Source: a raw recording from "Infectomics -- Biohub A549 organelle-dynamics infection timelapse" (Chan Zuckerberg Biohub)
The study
Live A549 human lung adenocarcinoma cells carrying fluorescent reporters were imaged in 3D over time on a combined label-free and light-sheet microscope, to follow organelles with and without flavivirus. With this marker there are 30 fields with Zika virus and 6 uninfected fields.

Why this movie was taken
It is one field of many, from well A3, Zika virus at MOI 5; nobody chose it for what it shows. Left panel: fluorescence, green = TOMM20 (mitochondria), magenta = pAL17 (viral infection reporter). From general knowledge, not the record, such sensors are anchored in the endoplasmic reticulum and move into the nucleus once cut by the viral protease. Right panel: label-free phase of the same field, one plane. 61 frames, 30 min apart, 5 to 35 h after infection (taking the archive's 'hours post perturbation' as the first frame); 0.227 µm per pixel. Fluorescence is a projection that may not span the cells' whole depth, shown with gamma 0.7 and fixed contrast; the brightest parts can saturate. Bleaching, drift and focus are uncorrected. Virus was added before filming began.

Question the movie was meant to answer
Do the reporter's location and brightness, the mitochondria and the cells' shape or number change over these 30 h, and if so when and in which cells?

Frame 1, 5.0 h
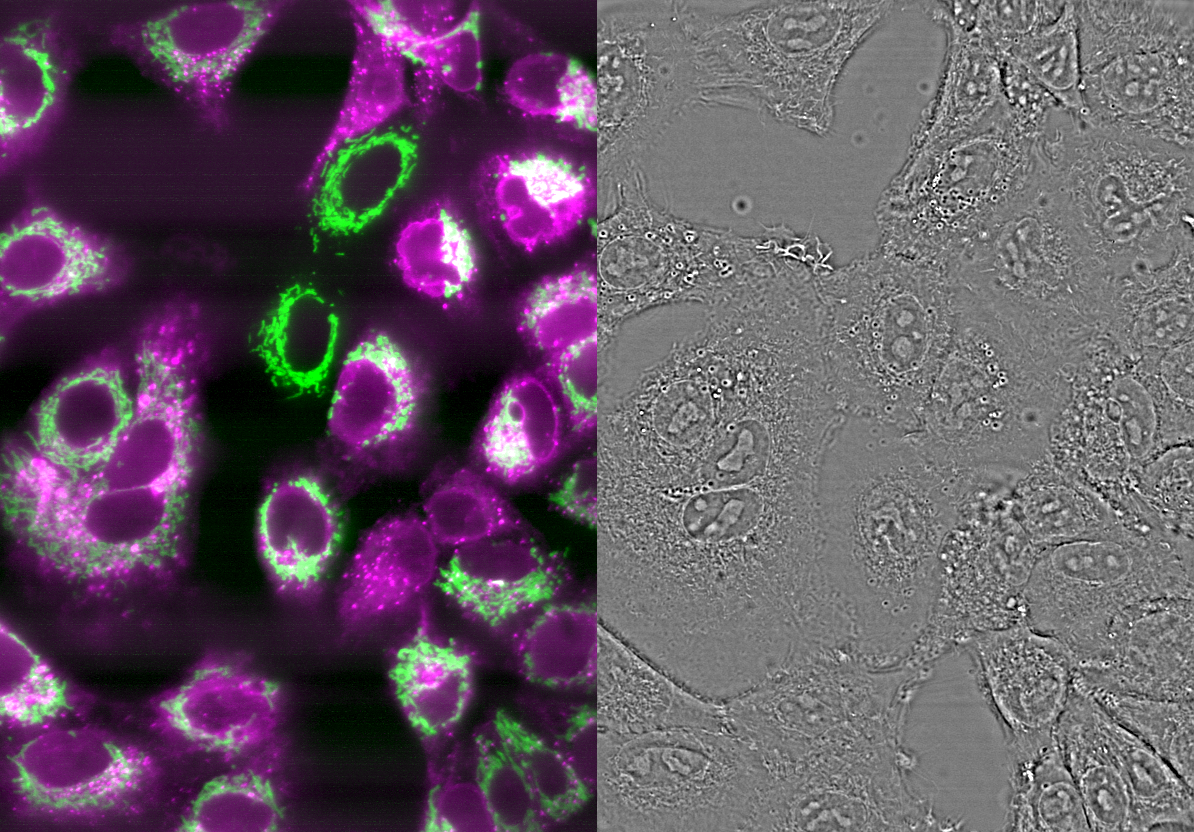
These A549 cells are at an early stage of infection, with organelles that look largely intact. Zika virus enters by endocytosis, and its RNA is translated at the ER into a polyprotein that the viral NS2B-NS3 protease helps cut. The same membranes then become replication sites. If pAL17 works like other ER-anchored sensors, cleavage should release its fluorescent part into the nucleus, so a rising nuclear signal would report protease activity cell by cell. TOMM20, in the mitochondrial outer membrane, shows whether the network, which touches the ER, fragments or collapses.

At 5 h, most cells are flat and spread, with clear nucleoli in phase and gaps in the monolayer. Mitochondria form short tubules and threads around the nucleus, and in several cells they pack to one side together with pAL17. The reporter marks nuclear rims, perinuclear cytoplasm and puncta, fitting an ER-anchored pool. Many nuclei also carry a moderate diffuse signal, but ER projected above or below them could contribute, so this is a baseline rather than proof of cleavage. Expression varies: two central cells have bright TOMM20 and almost no pAL17, so they cannot report infection, while some neighbours show pAL17 with little TOMM20. Some nuclei are already indented beside the packed organelles; whether infection caused this cannot be judged yet.

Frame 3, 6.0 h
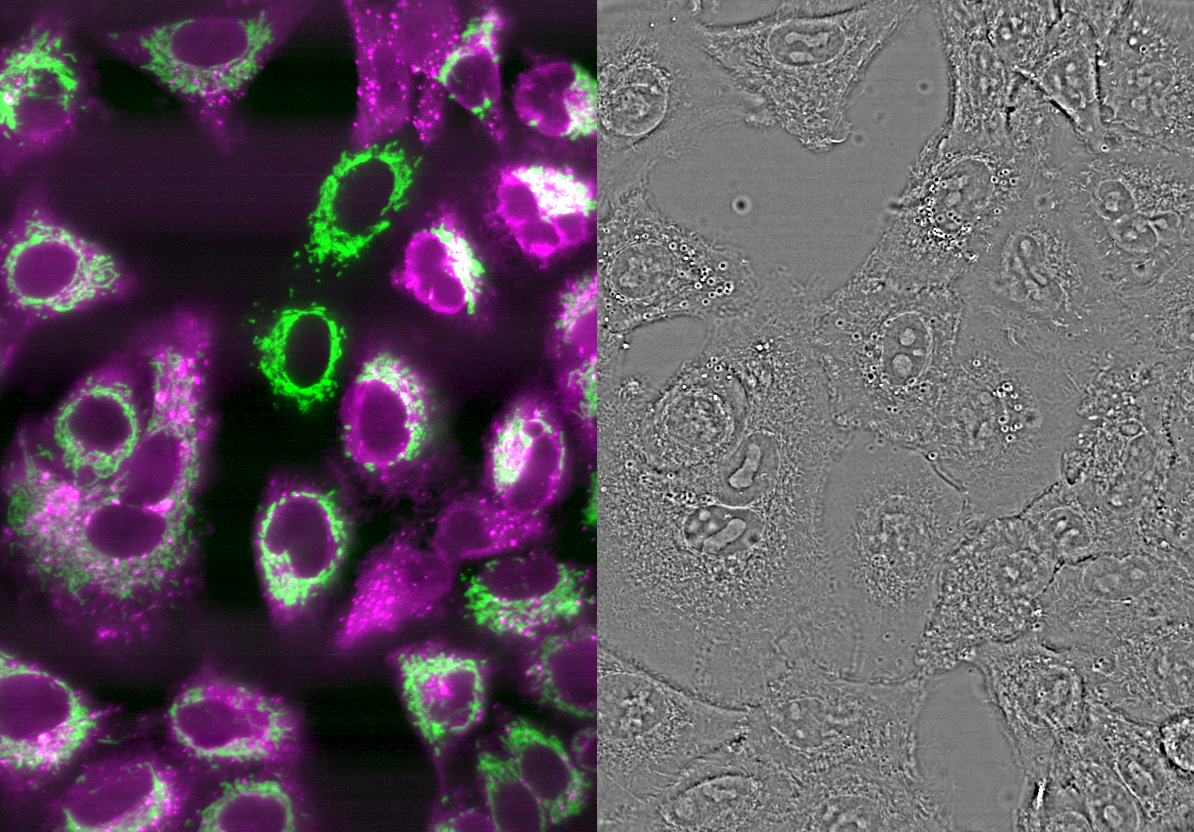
The cells give no sign yet of a protease-driven switch: pAL17 stays mostly on nuclear rims, perinuclear membranes and puncta, and no nucleus clearly fills with it. In several cells, including the central cell with a notched nucleus and the cell at the left edge, the nuclear interior is slightly dimmer against its surroundings than at 5 h. That supports the earlier caution that some of the diffuse nuclear signal came from overlying ER, although a small focus change could also explain it. If infection is under way, viral protease is probably still too scarce to shift the reporter visibly.

The mitochondria keep their short tubules and threads, repositioning without obvious fragmentation. Two neighbouring cells with strong pAL17 have deeply lobed nuclei next to packed mitochondria and a brighter reporter rim, but they were already indented, so these changes cannot be assigned to virus. Elsewhere cells shift and change outline modestly, consistent with ordinary A549 motility, and the monolayer stays attached.

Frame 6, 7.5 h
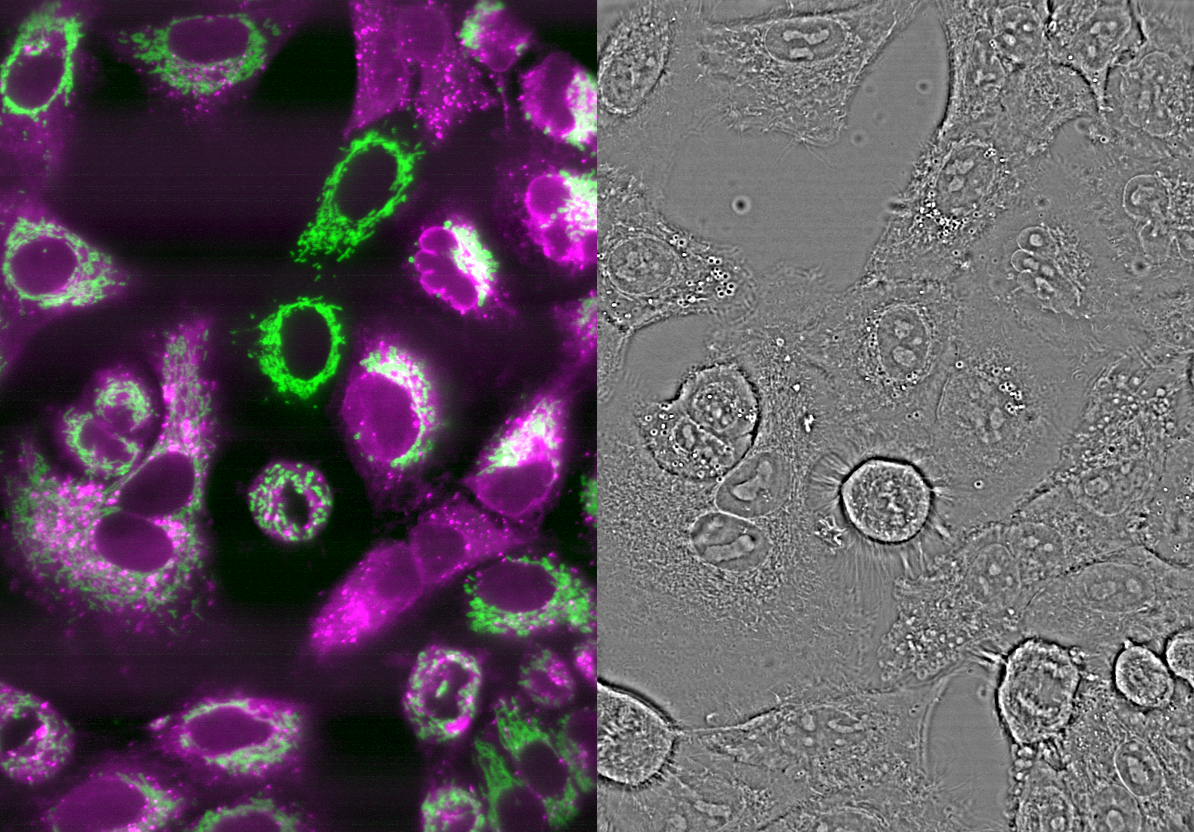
Several A549 cells are dividing, so the sudden rounding and shortened mitochondria here are best explained by mitosis, not viral damage. The cell beside the large two-nucleus cell rounded up by 6.5 h, had two daughters with separate nuclei by 7.0 h, and those daughters are flattening at 7.5 h. The central cell with the notched nucleus rounded up only in the last half hour, keeping retraction fibres on the substrate; its mitochondria are now short pieces around a dark core, probably the chromosomes and spindle. In other cells, CDK1-driven Drp1 activity causes such mitotic fission. Cells at the lower left and lower right have also rounded, and two small round neighbours there are probably new daughters.

Interphase cells keep threads and tubules, and pAL17 still shows no clear nuclear filling. One strong-pAL17 cell's nucleus has become more deeply lobed around its packed mitochondria, cause unknown. Mitosis breaks down the nuclear envelope, so post-division nuclear signal will need care.

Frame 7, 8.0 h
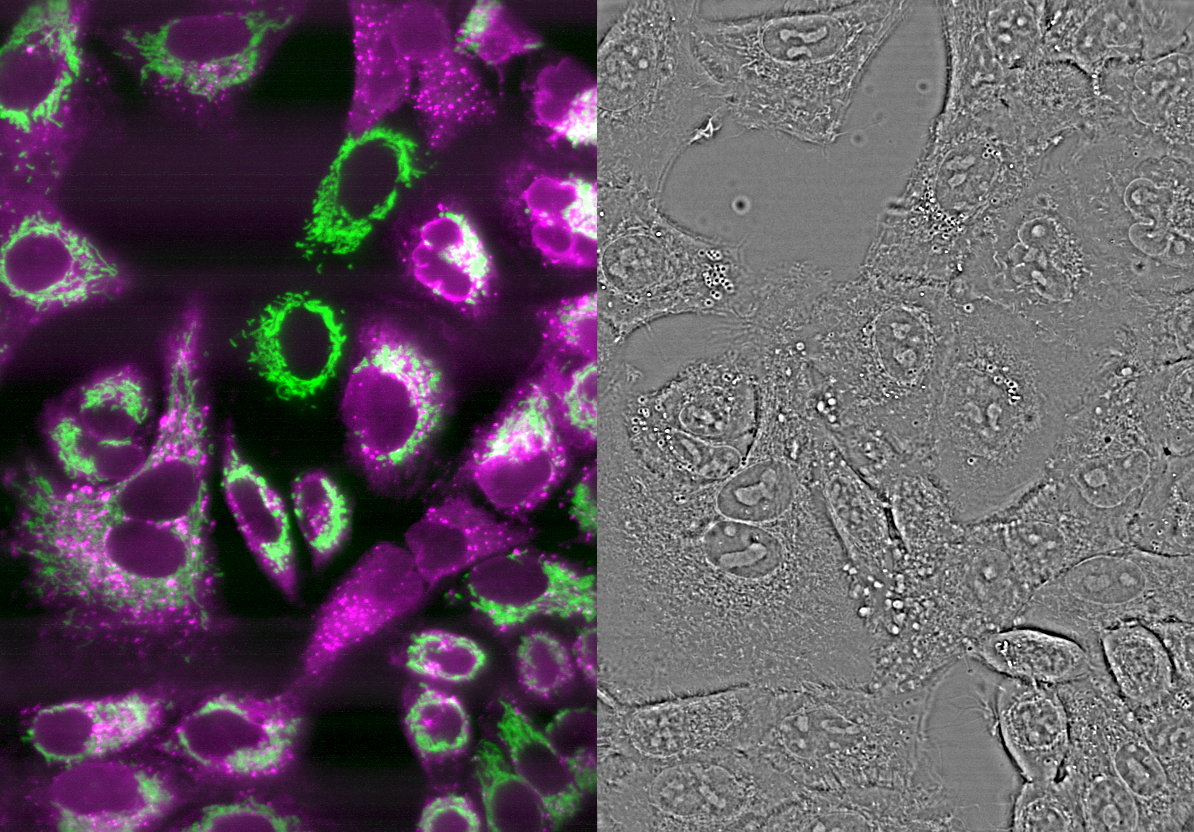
Division is completing in the A549 cells that had rounded, which supports mitosis over viral damage. The central round cell has split into two spindle-shaped daughters within this half hour, each with a nucleus and already respreading. Their mitochondria, short scattered pieces before, now pack densely along one side of each nucleus, while the slightly older daughters beside the two-nucleus cell carry longer, more connected threads. That fits inherited fragments refusing after mitosis, probably as Drp1 activity falls and mitofusins act. The rounded cell at the lower right has also become two cells; the lower-left one has flattened, though only one nucleus is clearly in view.

In the new central daughters pAL17 lies mainly in puncta and thin cytoplasm, and the clearer nucleus remains dim. Envelope breakdown has therefore not left an obvious nuclear reporter pool. Interphase cells show no switch either, and the lobed nuclei remain deeply indented beside their packed mitochondria. Infection status is still unreadable.

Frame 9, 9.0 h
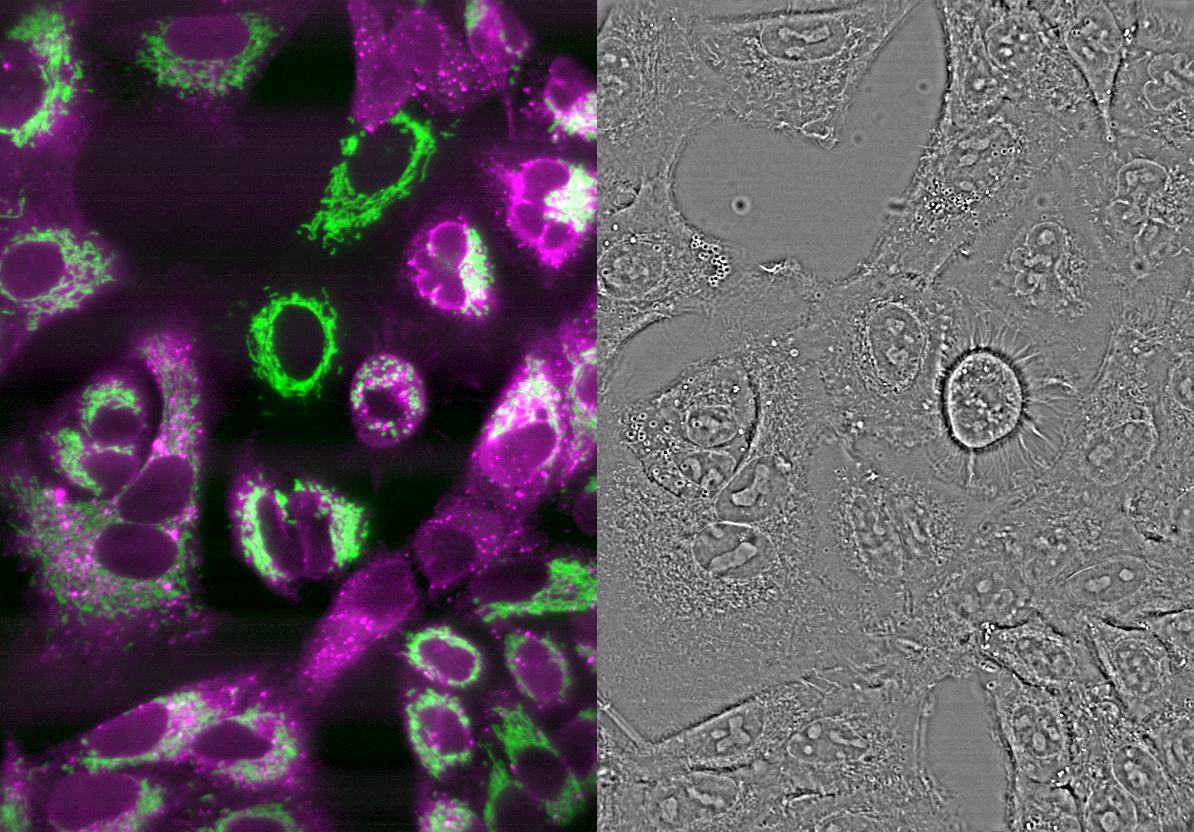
Another A549 cell, the large flat one beside the bright-TOMM20, pAL17-poor cell, has probably entered mitosis. It was still spread with an intact nucleus at 8.5 h, then rounded within half an hour, leaving radiating retraction fibres. Its tubules are now separate short pieces around a dark core, and pAL17 is in puncta with no nuclear rim, consistent with envelope breakdown. The earlier central cell looked the same before dividing, so virus-induced rounding is less likely, though division must still be seen.

That cell's two daughters have respread and flattened, their nuclei side by side and mitochondria on the outer flanks. The lower-right daughters are flattening too, so these cells still complete division and readhere. Their nuclei carry faint pAL17 and some internal spots, but no clear filling.

The top cell hints at something different. Its nucleus was a little dimmer than the reporter around it at 8 h and is now somewhat brighter, as its cytoplasmic puncta fade. That could be the first protease release in this field, or simply loss of overlying ER signal. In the strongly expressing lobed cells the lobes stay dim inside bright perinuclear reporter.

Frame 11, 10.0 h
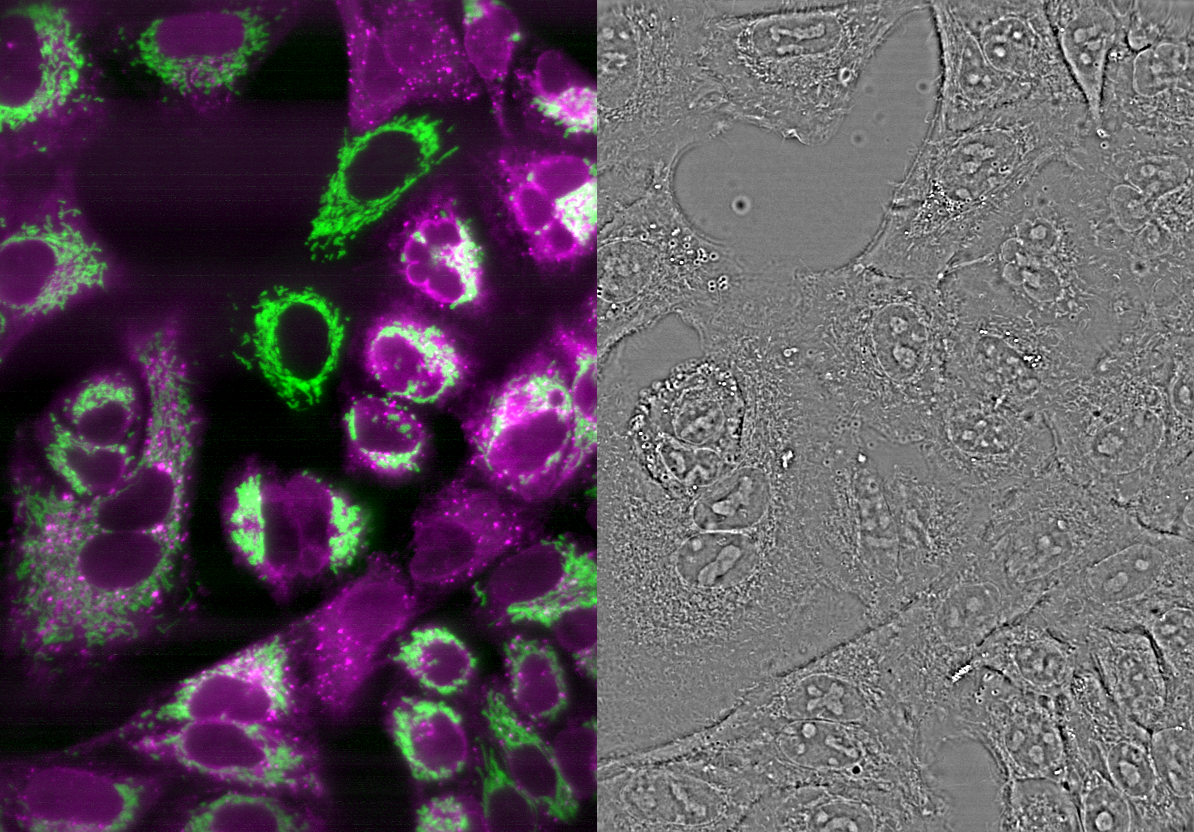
The top A549 cell is the first in which pAL17 clearly collects in the nucleus. Its nuclear signal is now almost twice that of the surrounding cytoplasm, having been below it at 8 h, and the nucleus is evenly filled. The cell has not divided, so mitotic carry-over cannot explain this; early cleavage by viral protease is the likeliest cause. In dengue-infected cells a similar ER-anchored sensor began moving into nuclei about 8 h after infection (PMC9640912).

The cell that rounded at 9 h was in mitosis, as suspected: it had split into two daughters by 9.5 h, and both are flat again with phase-visible nuclei at 10 h. Their mitochondrial pieces first surround the new nuclei, then gather into denser perinuclear bands, although some short pieces remain. Refusion is probably beginning, with transport along rebuilt microtubules. In these daughters pAL17 shows diffuse signal and spots over the nuclei; trapped protein or overlying ER in cells still spreading could explain this without protease.

Reporter around the two lobed, strongly expressing nuclei fades with the rest of the field, so bleaching probably contributes. The daughters beside the two-nucleus cell have gained a rim of high-contrast granules, of unknown cause, while their mitochondria stay thread-like.

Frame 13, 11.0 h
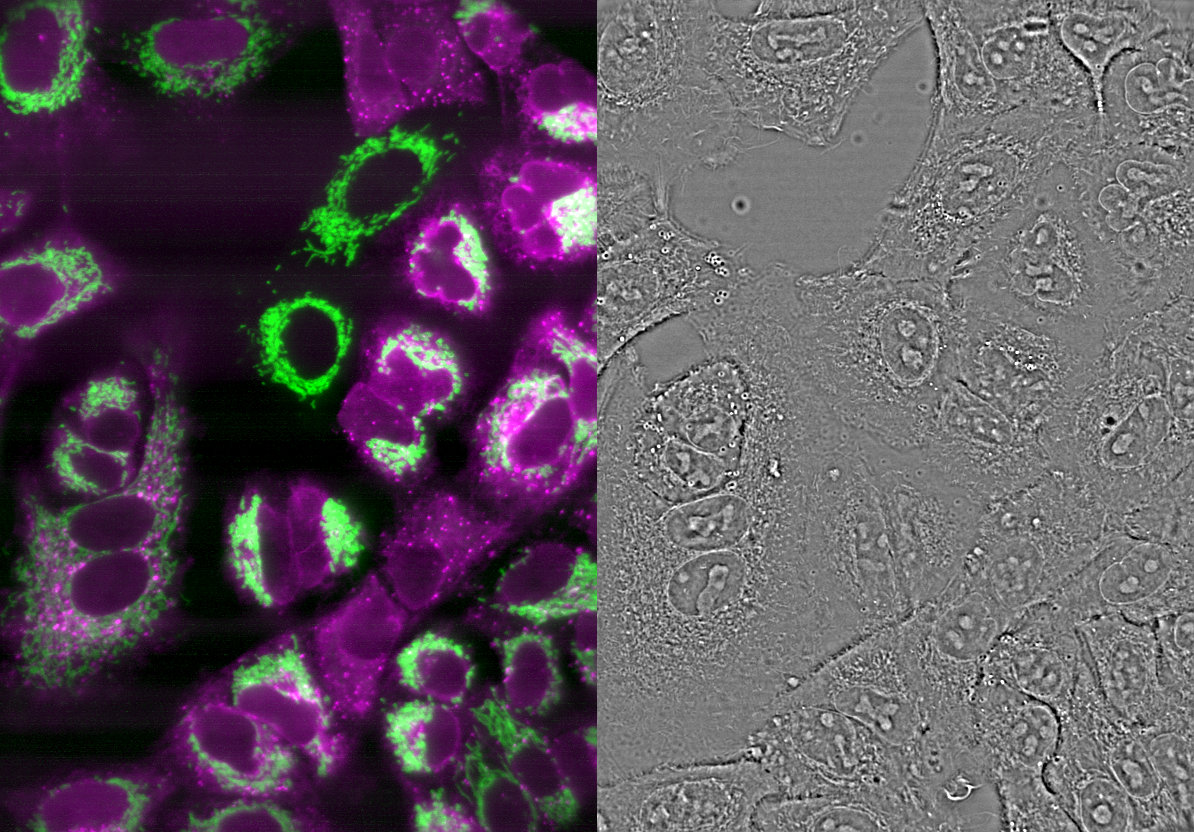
The newest A549 daughters, whose mother rounded up at 9 h, are finishing their return to interphase. They have spread against each other, and their mitochondria have moved from a scattered ring with pieces over the nuclei to dense caps mainly on the sides away from their shared border, as in the older central pair. Motors on rebuilt microtubules probably drive this. Most pAL17 spots over their nuclei have gone and the nuclei have not brightened, which favours overlying ER at 10 h over protease cleavage.

The top cell goes the other way: its nucleus now holds about twice the reporter signal of its cytoplasm and continues to gain contrast, while its mitochondria stay thread-like. It remains the one clear switch among the cells in full view. One large interphase cell to the right of the new daughters has a stronger perinuclear reporter patch among its mitochondria while its nucleus stays comparatively dim. Viral remodelling of ER could do this, but so could ordinary ER movement or focus.

Around the gaps, cells are spreading: a thin lamella now covers part of the large upper gap, and the bottom gap has narrowed. The granule rim on the daughters beside the two-nucleus cell is less conspicuous, so it was not progressive damage.

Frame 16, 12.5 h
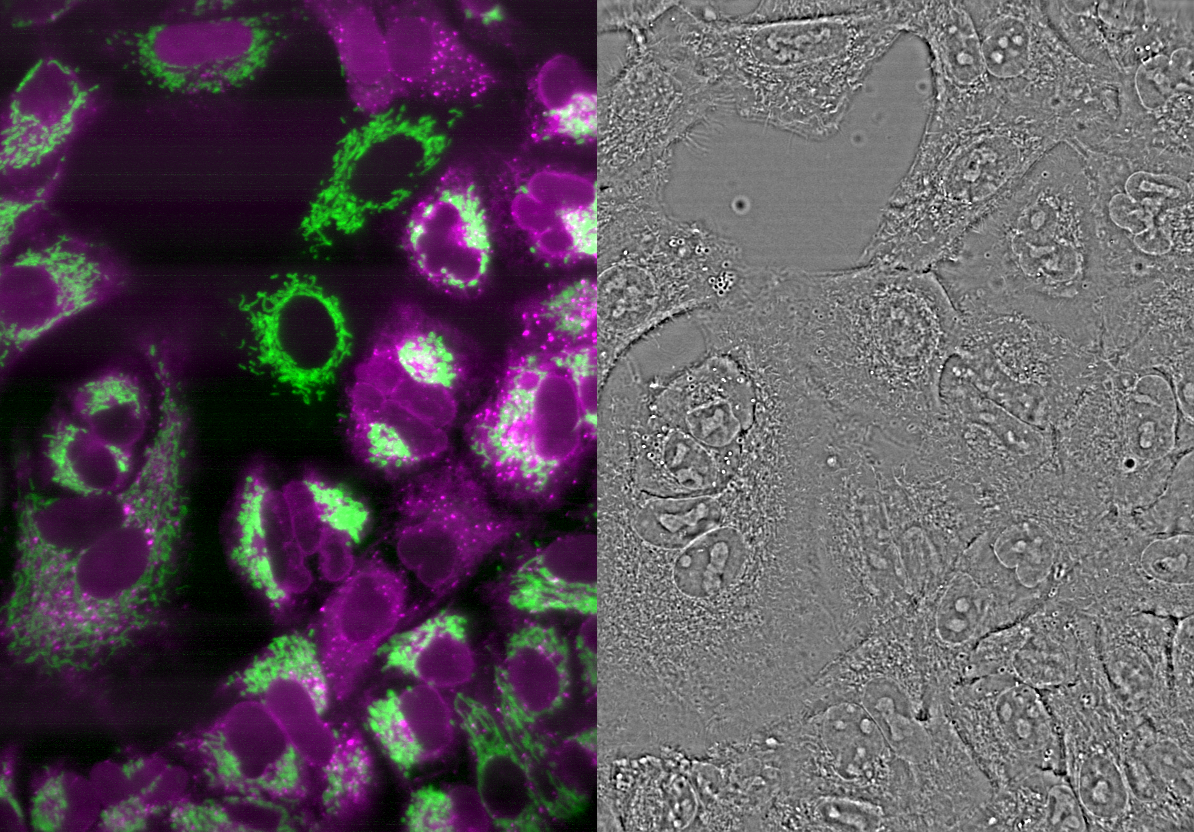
The reporter switch deepens in the top A549 cell: nuclear pAL17 rises from about twice its cytoplasm at 11 h to well over twice, with long mitochondrial threads still beside the nucleus. Cleavage by viral protease fits this best, and it runs ahead of any visible mitochondrial damage.

Cell division continues and may expose other infected cells. The lower-left cell, whose nucleus already stood out at 10–11 h, rounds at 11.5 h and is two smaller cells by 12 h; at 12.5 h the lobed nuclei there are brighter than their thin cytoplasm. The upper-left cell had a dim nucleus before it narrowed and apparently divided by 12 h, and its daughter's nucleus is still only moderately marked. Filling so soon after mitosis could reflect cleavage or protein trapped as envelopes re-form.

In the pair born after the 9 h rounding, mitochondria contract from crescents into compact clusters beside increasingly lobed nuclei, and the right nucleus of the older central pair becomes notched. Zika can gather replication membranes on one side of the nucleus in A549 cells (PMC13288479), so infection is possible; but lobed nuclei beside packed mitochondria also occur in uninfected wells, and neither pair's nuclei fill.

